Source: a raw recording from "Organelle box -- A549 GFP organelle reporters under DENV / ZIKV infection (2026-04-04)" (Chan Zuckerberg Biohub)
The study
Live A549 human lung adenocarcinoma cells, each well carrying one GFP-tagged organelle marker, were imaged in 3D every 6 h on a spinning-disk confocal. For each marker there were uninfected, Dengue-virus and Zika-virus wells.

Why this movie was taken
It is one of nine fields from the Zika well (D6) of the PEX3 line, part of a systematic collection for comparing organelles across the three conditions; it was not chosen for what it shows. Left: GFP-tagged PEX3, a peroxisome marker, as a maximum projection that may not span the whole cell depth (gamma 0.7, fixed contrast, brightest parts can saturate). Right: one plane of label-free phase of the same field, reconstructed from brightfield. Scale 0.352 µm per pixel. Five frames, at 0, 6, 12, 18 and 24 h after the first; filming began a few hours after virus was added, dose not given. No channel reports which cells are infected. Cells can move, divide or detach unseen between frames. Bleaching, drift and focus are uncorrected. Fields of one well may overlap and are not independent replicates.

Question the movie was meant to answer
Over 24 h in the Zika-virus well, do the number, brightness or distribution of PEX3-GFP spots, or the shape and number of cells, change, and does any change differ from the uninfected and Dengue wells?

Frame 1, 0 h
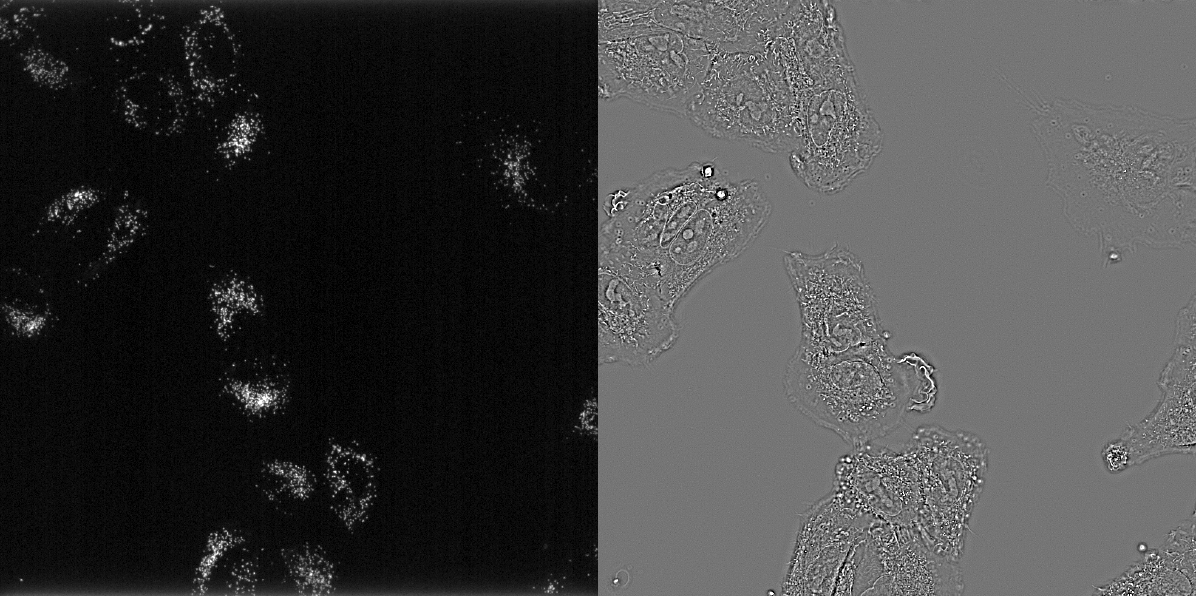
These A549 lung carcinoma cells carry GFP-tagged PEX3, a membrane protein that docks PEX19 and its cargo so that new membrane proteins can be inserted into peroxisomes. Peroxisomes shorten very-long-chain fatty acids, make ether-lipid precursors and handle hydrogen peroxide. They travel mainly along microtubules, multiply by growth and fission, and also carry MAVS, an adaptor for antiviral signalling. Zika replicates on remodelled ER membranes. In other work its capsid binds PEX19 and lowers peroxisome abundance, although the loss does not require that binding [PMC8874546]; in astrocytes PEX proteins were reduced 24 h after infection and more strongly at 48 h [PMC6678468]. The experiment asks whether any such loss or rearrangement appears over the next day.

A few hours after virus was added, the cells still have a mostly healthy form: flat, adherent islands on open substrate, with nuclei and nucleoli visible in several cells. The lower cell of the central pair pushes out a thin lamella that ends in a highly refractile, folded crescent, probably a membrane ruffle at its leading edge. The peroxisomes are abundant, discrete puncta that surround some nuclei and leave them dark, but gather in a dense cap on one side of others, probably near the microtubule-organizing centre. In the densest cap, overlapping spots cannot be counted separately. This variety probably reflects ordinary differences between cells; nothing here identifies infected ones.

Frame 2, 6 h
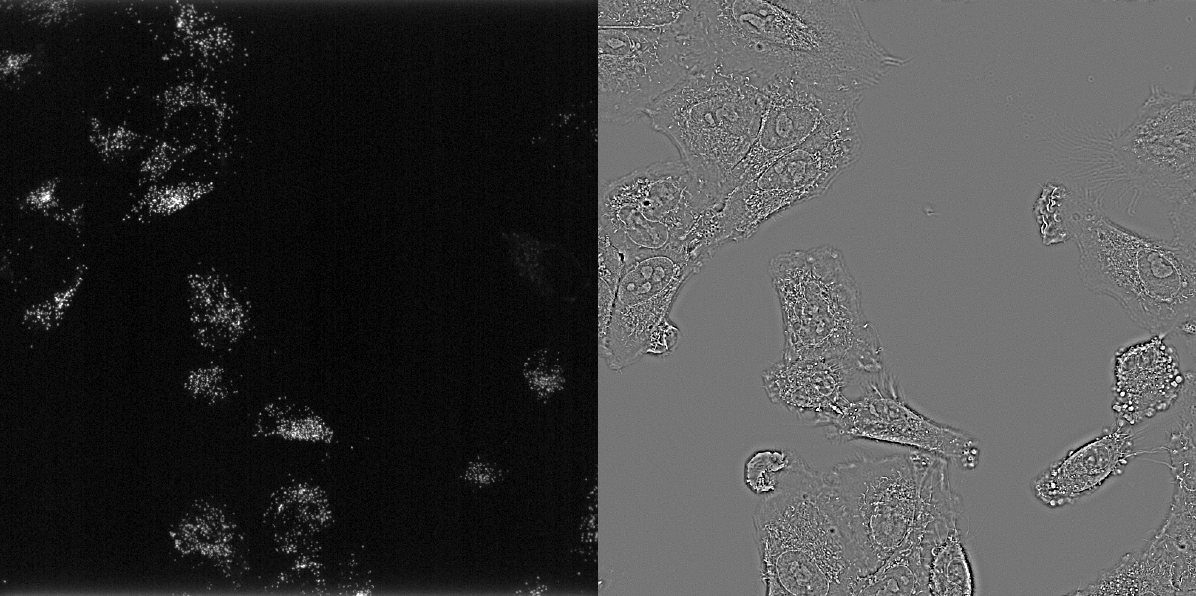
The islands are still migrating and rearranging, and most cells keep a full set of separate peroxisomes. The upper and left islands have drawn together, and the central pair is now a chain of three; a division or a cell moving in could explain the third, since six hours is too long to trace identity.

Peroxisomes follow the new cell shapes. They spread through the upper central cell, pack densely in its elongated neighbour and line up along a narrow process in a left-hand cell, as expected of organelles moving on microtubules.

On the right, two cells are compact, refractile and studded with blebs, with peroxisomes in tight clusters. They may be stressed, dying or respreading after division; similar blebbed pairs occur in an uninfected field, so this form is not specific to Zika. Above them, a flat cell has only faint GFP: a haze with a few very dim granules beside the nucleus and a thin rim around it, and none of the bright puncta of its neighbours. A folded ruffle at its front suggests it is crawling normally. Peroxisome loss could leave PEX3 elsewhere, for example in the ER, which it can enter in human cells [PMC5064655], but low expression, autofluorescence or a missed focal depth are equally possible. One such cell is not evidence of a Zika effect.

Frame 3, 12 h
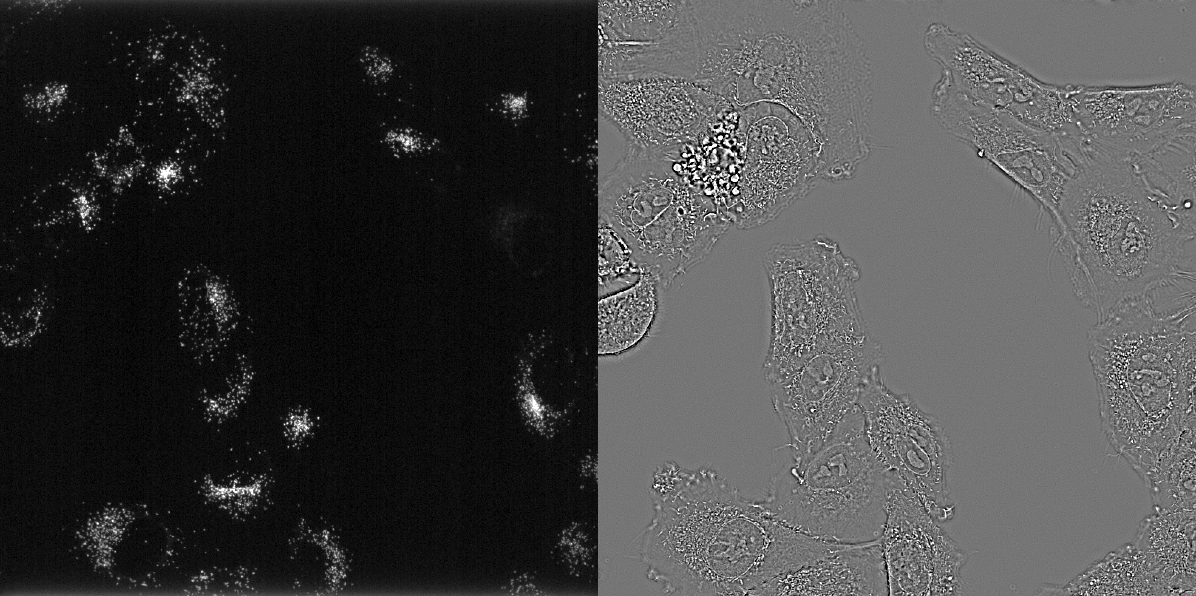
Several well-spread cells now carry their peroxisomes on one side. In the upper central cell, the scatter of 6 h has become a dense patch along one flank of the nucleus beside sparse puncta, with the cell's total PEX3 signal almost unchanged, so the organelles were redistributed rather than lost. Its neighbour has a crescent, and a cell below holds a straight bar next to its nucleus. Microtubule motors probably gathered them near the centrosome as cells repolarised; organelle crowding, including by viral ER membranes, could do the same. Clusters across the field are not clearly denser than before, and puncta remain abundant, so neither general collapse nor widespread loss is apparent.

Cells keep moving into open substrate: a chain of three flat cells with compact peroxisome clusters now occupies the gap at upper right. In the upper-left island, a mass of refractile blebs is probably a dying, fragmenting cell; discrete puncta lie at the same place, in it or in a cell beneath. Two smooth, domed cells at the left edge, one with peroxisomes around its periphery, could be fresh daughters or cells losing adhesion. The blebbed pair on the right is gone, and flat cells occupy the area; respreading or replacement would fit.

The faint flat cell, probably the same one, still has diffuse GFP and almost no puncta, making a missed focal depth less likely. Its spread form argues against overt damage, but infection status remains unknown.

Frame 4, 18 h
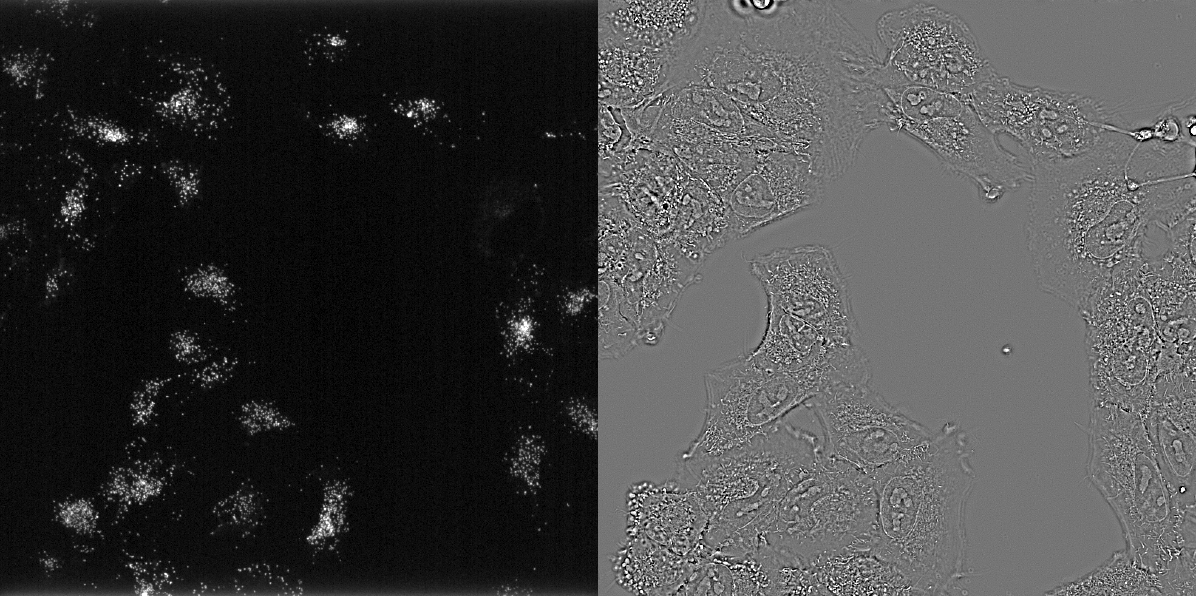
The population is still growing and closing gaps: cells cover about two thirds of the field, up from under 60%, the upper-left island now touches the right-hand chain, and more cells crowd below the central column, through division, migration or both.

Peroxisomes remain abundant, separate puncta, many of them gathered into juxtanuclear clusters. At the top of the central column, two nuclei now abut and the peroxisomes cap their opposite sides, facing away from each other. The upper cell has lost most of its sparse puncta, and its cap carries about a quarter less PEX3 signal than the whole cell did at 12 h. Inward, probably dynein-driven transport could gather the organelles but would not by itself remove signal; some may have been degraded, or the cell may have divided and shared its peroxisomes with the nucleus below. Alternatively, the neighbour has simply moved up against it. The straight bar is gone and looser clusters occupy that area, so it was probably a transient arrangement, if the same cell is still there. One-sided clustering was already present at the start and is common in uninfected cells, so it cannot be assigned to Zika.

In the upper-left island, flat cells replace the domed pair, and the blebbed mass has largely gone; respreading or clearance would fit. At lower left, newly blebbed cells still hold discrete peroxisomes, so surface blebbing has not brought peroxisome loss. The faint cell, probably the same one, remains spread and nearly puncta-free, favouring a stable cell difference over progressive damage.

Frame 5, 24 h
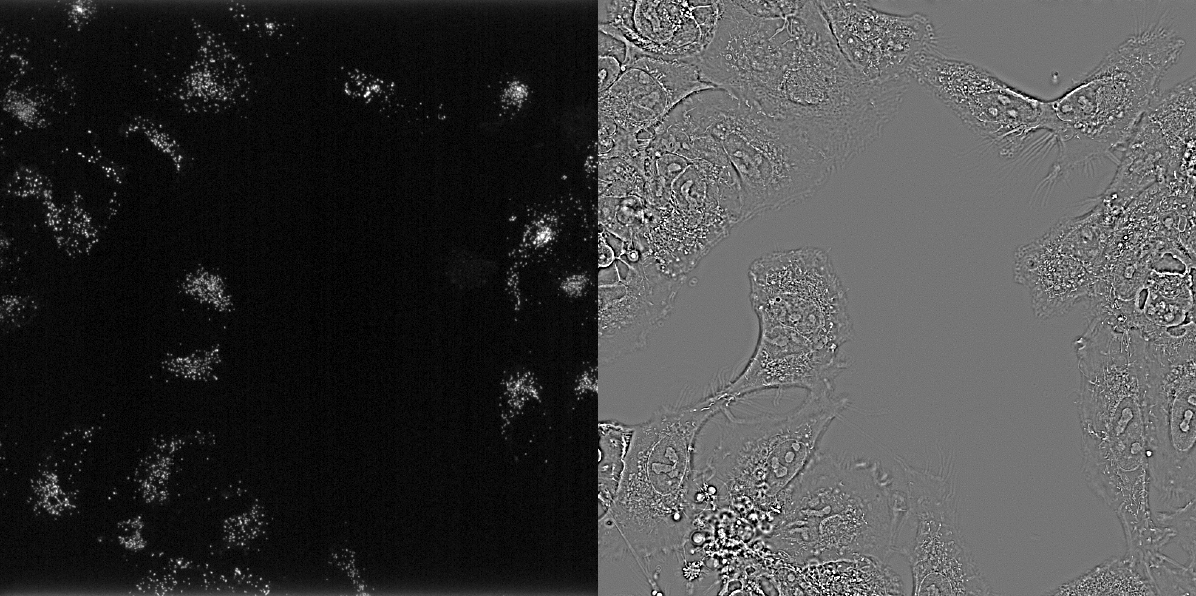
Most cells are still spread and motile at 24 h, and peroxisome positions change with them, but the lower half of the field has lost peroxisome signal. Total PEX3-GFP is about a quarter below its 18 h level and there are about 14% fewer resolvable puncta, while cell cover and the brightness of single puncta are steady. This points to cells leaving or breaking up rather than every cell thinning its peroxisomes. The bright cluster at lower centre, one of the largest single sources, is gone, and its cell appears to have retracted toward the field edge. At lower left, refractile vesicles suggest that a blebbed cell has fragmented; the compact cluster of puncta there could belong to a cell beneath.

The two upper cells of the right-hand chain have stretched into a bridge with retraction fibres beneath, and their peroxisome clusters have moved farther apart. Clustering is not progressing everywhere. An upper-left cell has a broader scatter, while the paired nuclei of the central column keep caps on opposite sides. On the right, puncta trail from a dense cluster, probably along microtubules.

The faint cell, if the same one, is now more compact and dimmer, and nearly puncta-free. A second faint, diffuse patch lies near the right edge, so a division of the first cell or the arrival of a similar one is possible.

This field shows no general peroxisome loss within its cells. Similar one-sided clusters and blebbed cells occur in uninfected fields, so attributing either to Zika would need an infection marker and more wells.

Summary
A549 cells distribute peroxisomes along microtubules, so the organelles' arrangement changes as cells migrate and repolarise. PEX3-GFP marks these organelles through a membrane protein needed to build them. At 0 h most cells already held abundant puncta, spread around the nucleus in some and gathered on one side in others. By 6 h the islands had rearranged and peroxisomes followed the new cell shapes. At 12 h several cells carried one-sided clusters, one held a transient bar beside its nucleus, and a chain of cells had moved into the gap at upper right. By 18 h the islands were more crowded, and in the central column two abutting nuclei had peroxisome caps on opposite sides. At 24 h some cells kept tight caps while others had looser scatter, so clustering was not a one-way change, and signal fell in the lower half of the field where a bright cell left and another probably fragmented. Blebbing or fragmenting cells appeared locally at 6, 12, 18 and 24 h, but most cells stayed spread and motile. From 6 h, one faint, diffuse cell, probably the same one until at least 18 h, lacked obvious puncta.

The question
The movie answers the question partly. Resolvable puncta rise by about a third to 18 h as cells fill the field, then fall by about 14% at 24 h, when total PEX3-GFP drops by about a quarter. Single puncta do not dim, and the fall is confined to the lower half, so departing or fragmenting cells explain it better than a general loss. Dense clusters still hide some puncta. Distribution changes in individual cells, but local crowding of puncta shows no steady field-wide trend. Cells repeatedly change shape, and cover rises from about 40% to 65% of the field through spreading, division, migration or a mixture.

Two uninfected fields, two Dengue fields and one other Zika field give limited context. Puncta per cell-covered area fall by about 27% over 24 h here and 15% in the other Zika field, against 6% and 14% in the uninfected fields and between a 2% rise and a 12% fall in the Dengue fields. The late drop in signal is largest here; the other fields change by -8% to +13%. One-sided caps occur in all three conditions, and blebbed cells and membrane ruffles also occur without virus. With one well per condition, few fields and no infection marker, no difference can be assigned to Zika.

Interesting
1. The faint cell (6–18 h, probably also 24 h) shows haze, a few very dim granules and a thin rim around the nucleus. It could lack peroxisomes and hold PEX3 in the ER, express little PEX3-GFP, or be an autofluorescent non-expresser. No comparable cell stood out in the two uninfected and two Dengue fields, but one or two such cells are too few to link to virus, and a second faint patch at 24 h makes identity uncertain. Staining for GFP, PMP70, catalase, an ER marker and viral envelope protein would separate these.

2. The upper central cell, probably the same one to 12 h, goes from a loose cluster (0 h) to scatter (6 h) to a dense patch with scatter (12 h) at nearly constant total signal, which supports reversible redistribution. The tight cap of 18–24 h carries about a quarter less signal and sits back to back with a second capped nucleus, so division or loss may have contributed as well as transport. Imaging every minute with centrosome, microtubule and nuclear labels, with and without dynein inhibition, would test it; staining for viral double-stranded RNA would test a link to infection.

3. Blebbed cells keep discrete peroxisomes (6 and 18 h), so blebbing may precede peroxisome breakdown or be survivable. The puncta are clear at both times, but the cells' fates are not: flat cells occupy the right-hand site by 12 h, while vesicles lie at lower left by 24 h. In an uninfected field, flat cells likewise occupy the site of a blebbed pair 6 h later. Imaging every few minutes with a caspase reporter and a membrane-permeability dye would distinguish recovery from death.

